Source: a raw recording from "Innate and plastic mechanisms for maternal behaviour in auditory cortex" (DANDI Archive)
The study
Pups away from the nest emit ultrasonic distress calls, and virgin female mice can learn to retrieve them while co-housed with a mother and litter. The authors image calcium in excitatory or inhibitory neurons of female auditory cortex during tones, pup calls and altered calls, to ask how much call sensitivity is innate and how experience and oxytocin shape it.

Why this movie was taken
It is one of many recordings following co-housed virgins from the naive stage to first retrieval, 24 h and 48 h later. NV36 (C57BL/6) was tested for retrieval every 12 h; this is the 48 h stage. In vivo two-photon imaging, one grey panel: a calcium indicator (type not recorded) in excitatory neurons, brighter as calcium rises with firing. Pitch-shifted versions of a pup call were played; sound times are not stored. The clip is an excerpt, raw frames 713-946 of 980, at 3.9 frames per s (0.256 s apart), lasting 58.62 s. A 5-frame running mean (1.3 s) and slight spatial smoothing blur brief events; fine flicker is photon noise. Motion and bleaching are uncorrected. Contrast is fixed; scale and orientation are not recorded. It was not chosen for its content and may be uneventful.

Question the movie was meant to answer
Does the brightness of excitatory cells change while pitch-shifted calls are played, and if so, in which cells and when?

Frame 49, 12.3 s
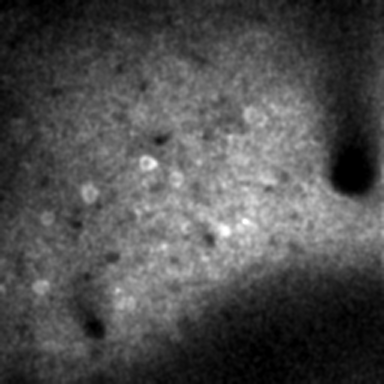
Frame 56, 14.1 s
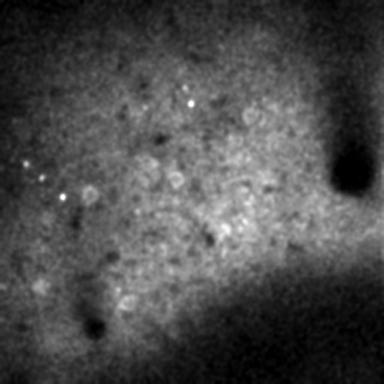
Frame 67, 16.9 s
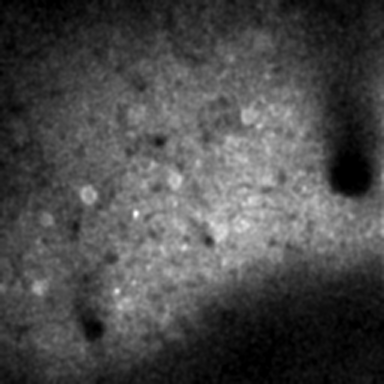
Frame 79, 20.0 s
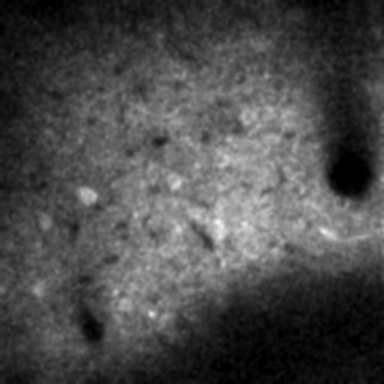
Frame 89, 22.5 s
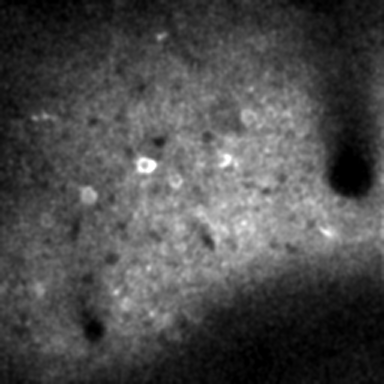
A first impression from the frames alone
One excitatory soma keeps a 10.2 s rhythm while its neighbours do not, and its response size varies widely. Seen: the soma brightens near 12.3, 22.5, 32.5 and 53.1 s, and faintly near 42.3 s. The adjacent ring cell and capillary barely change. The second response fills the whole cell and the fourth is almost absent. Known: other recordings of this mouse and another mouse show about the same interval. Inference: the cell is probably locked to the sound schedule. The strong-to-faint-to-moderate sequence is not a simple adaptation decline, so response size could carry pitch tuning, state or trial-to-trial unreliability.

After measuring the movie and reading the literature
One auditory neuron answers scheduled calls with varying strength
In a mouse that had learned to fetch pups, one auditory-cortex neuron lit up at a regular 10.24-second spacing that is probably the call schedule, in five clear and one marginal of six beats; its response size varied about ninefold, and why it varies could not be tested because the order of the calls is not stored.

What could not be tested comes first. Sound times and call order are not stored, so neither the link to sound nor the link to pitch can be checked directly, and the clip holds only six trials.

The neuron and its regular spacing are real. In the clip from 48 h after first retrieval, one soma beside a capillary brightens on a 10.24 s grid. Eight peaks were detected: five clear or faint ones and one marginal one sit on the grid, and two do not (6.9 s, clear; 30.2 s, tiny). Three nearby ring cells show no matching events. Motion does not explain it, and a 1.3 s running mean cannot create a 10 s spacing.

The spacing most likely belongs to the experiment. The six onsets fall within about 2.5 frames of multiples of 40 raw frames. Nine of 75 regions in another mouse, NV32, share that phase, and recording lengths of 980, 820 and 1220 frames each equal 20 plus a whole number of 40-frame trials. Locking is far from universal: none of 141 regions in the two NV37 clips qualifies, only 1 of 67 does in this clip, and pooled onsets do not single out 40 frames.

The same soma can be found in the 24 h pitch recording, where registration predicts. Over the same trial numbers, 18 to 23, its peaks were 0.77, 0.99, 1.38, 0.37, 0.28, 0.69, against 0.12, 0.75, 1.07, 0.36, 0.13, 0.27 at 48 h. The correlation is 0.88 (permutation p = 0.03, uncorrected), but the rank correlation is 0.60 (p = 0.12), the largest response is clipped, and trial 18 differs sixfold. A touching cell at 24 h fired strongly in trials 18, 21 and 22 only. That argues against one shared arousal signal, although the target also answered trial 18. If both sessions used one call order, pitch preference would explain the similarity. That order is an assumption, and the other 86 matched regions show no agreement, though few are sound-locked. Variability without tuning is about equally likely; 12 other locked regions also vary.

The finding is mostly ordinary. Variable responses to repeated sounds (PMC12685297) and stability of complex-sound responses across days (PMC9347310) are known. What is left is a single-cell lead in a mouse that had learned to retrieve. The source abstract reports call-evoked excitatory responses; the paper itself could not be opened. Sorting all 24 trials of both recordings by the true call order would decide it.

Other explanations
1. Trial-to-trial variability or brain state without pitch tuning, about 0.5. For: 12 other locked ROIs, in NV36 24 h and NV32, also vary (CV 0.30-0.72); trial 18 differs between stages; such variability is standard (PMC12685297). Against: cross-stage similarity (p about 0.03, uncorrected) and a touching cell with a different set of preferred trials, which one shared gain would not give.

2. Endogenous rhythm unrelated to sound, below 0.04. Against: same raw-frame phase in another session of this mouse and in NV32.

3. Monotonic adaptation. Against: both stages peak at the third trial in the clip and partly recover at the sixth. A fixed slow session trend is not excluded and would also give cross-stage similarity.

4. Motion, focus or neuropil artefact, below 0.03. Against: soma-shaped difference images for 5 of 6 on-grid events (faint at 43.3 s), no motion correlation, silent neighbours.

5. Bleed from the bright neighbour at 24 h may add to trials 18, 21, 22; r stays about 0.85 with it excluded or with only the left half of the soma.

6. Different cells matched across stages: unlikely (offset agrees within 1 px), but the focal planes differ somewhat, which also could explain the neighbour's silence at 48 h.

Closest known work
Nearest: PMC9347310 (opened, passages): two-photon imaging of identified L2/3 excitatory auditory-cortex neurons over 5 days; responses to complex sounds are more stable than those to tones. Same: one identified cell's sound response across days. Differs: no pup calls, pitch shifts or maternal experience. Left as new here: one cell, six trials, with pup calls, in a post-retrieval virgin; not a demonstrated result.

PMC12685297 (opened, passages): high trial-by-trial variability of auditory-cortex ensembles to the same sound; tones and holography.

PMC7459331 (opened, passages): sparse reliable L2/3 neurons with large responses to a trained sound; chords or noise.

PMC10499203 (opened, passages): locomotion alters sound responses; supports the state rival.

PMC8387235 (opened, passages): same co-housing paradigm; photometry and units.

PMC13321355 (opened, passages): brain-wide pup-call responses; cites the source study.

PMC11538960 (opened, passages): vocalisation responses in developing auditory cortex.

PMC7677212: not openable.

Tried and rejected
- Pooled onset phase: no clustering in the main movie (R 0.01, null95 0.15), NV36 tempo or either NV37 movie; clustering in NV32 (0.31, null95 0.13) and weakly in NV36 24 h (0.22, null95 0.17). The null ignores shared activity, so it is lenient, and 40 frames is not the top period in either.
- Some p<.01 ROIs have other phases: main 1, NV36 24 h 2, NV32 2, NV37 1.
- Fixed four-stimulus cycle: not supported by population similarity; the 24 h cell gives 0.77 vs 0.28 for trials 18 and 22.
- Cross-stage trial agreement in the other 86 matched ROIs: none.
- Whole-trace lag scan: zero lag best (r 0.85), but 0.73 at 40 frames and 0.74 at -120, so it reflects the shared clock and is not used as evidence of tuning.
- The touching cell also has an off-grid event at raw frame 866.

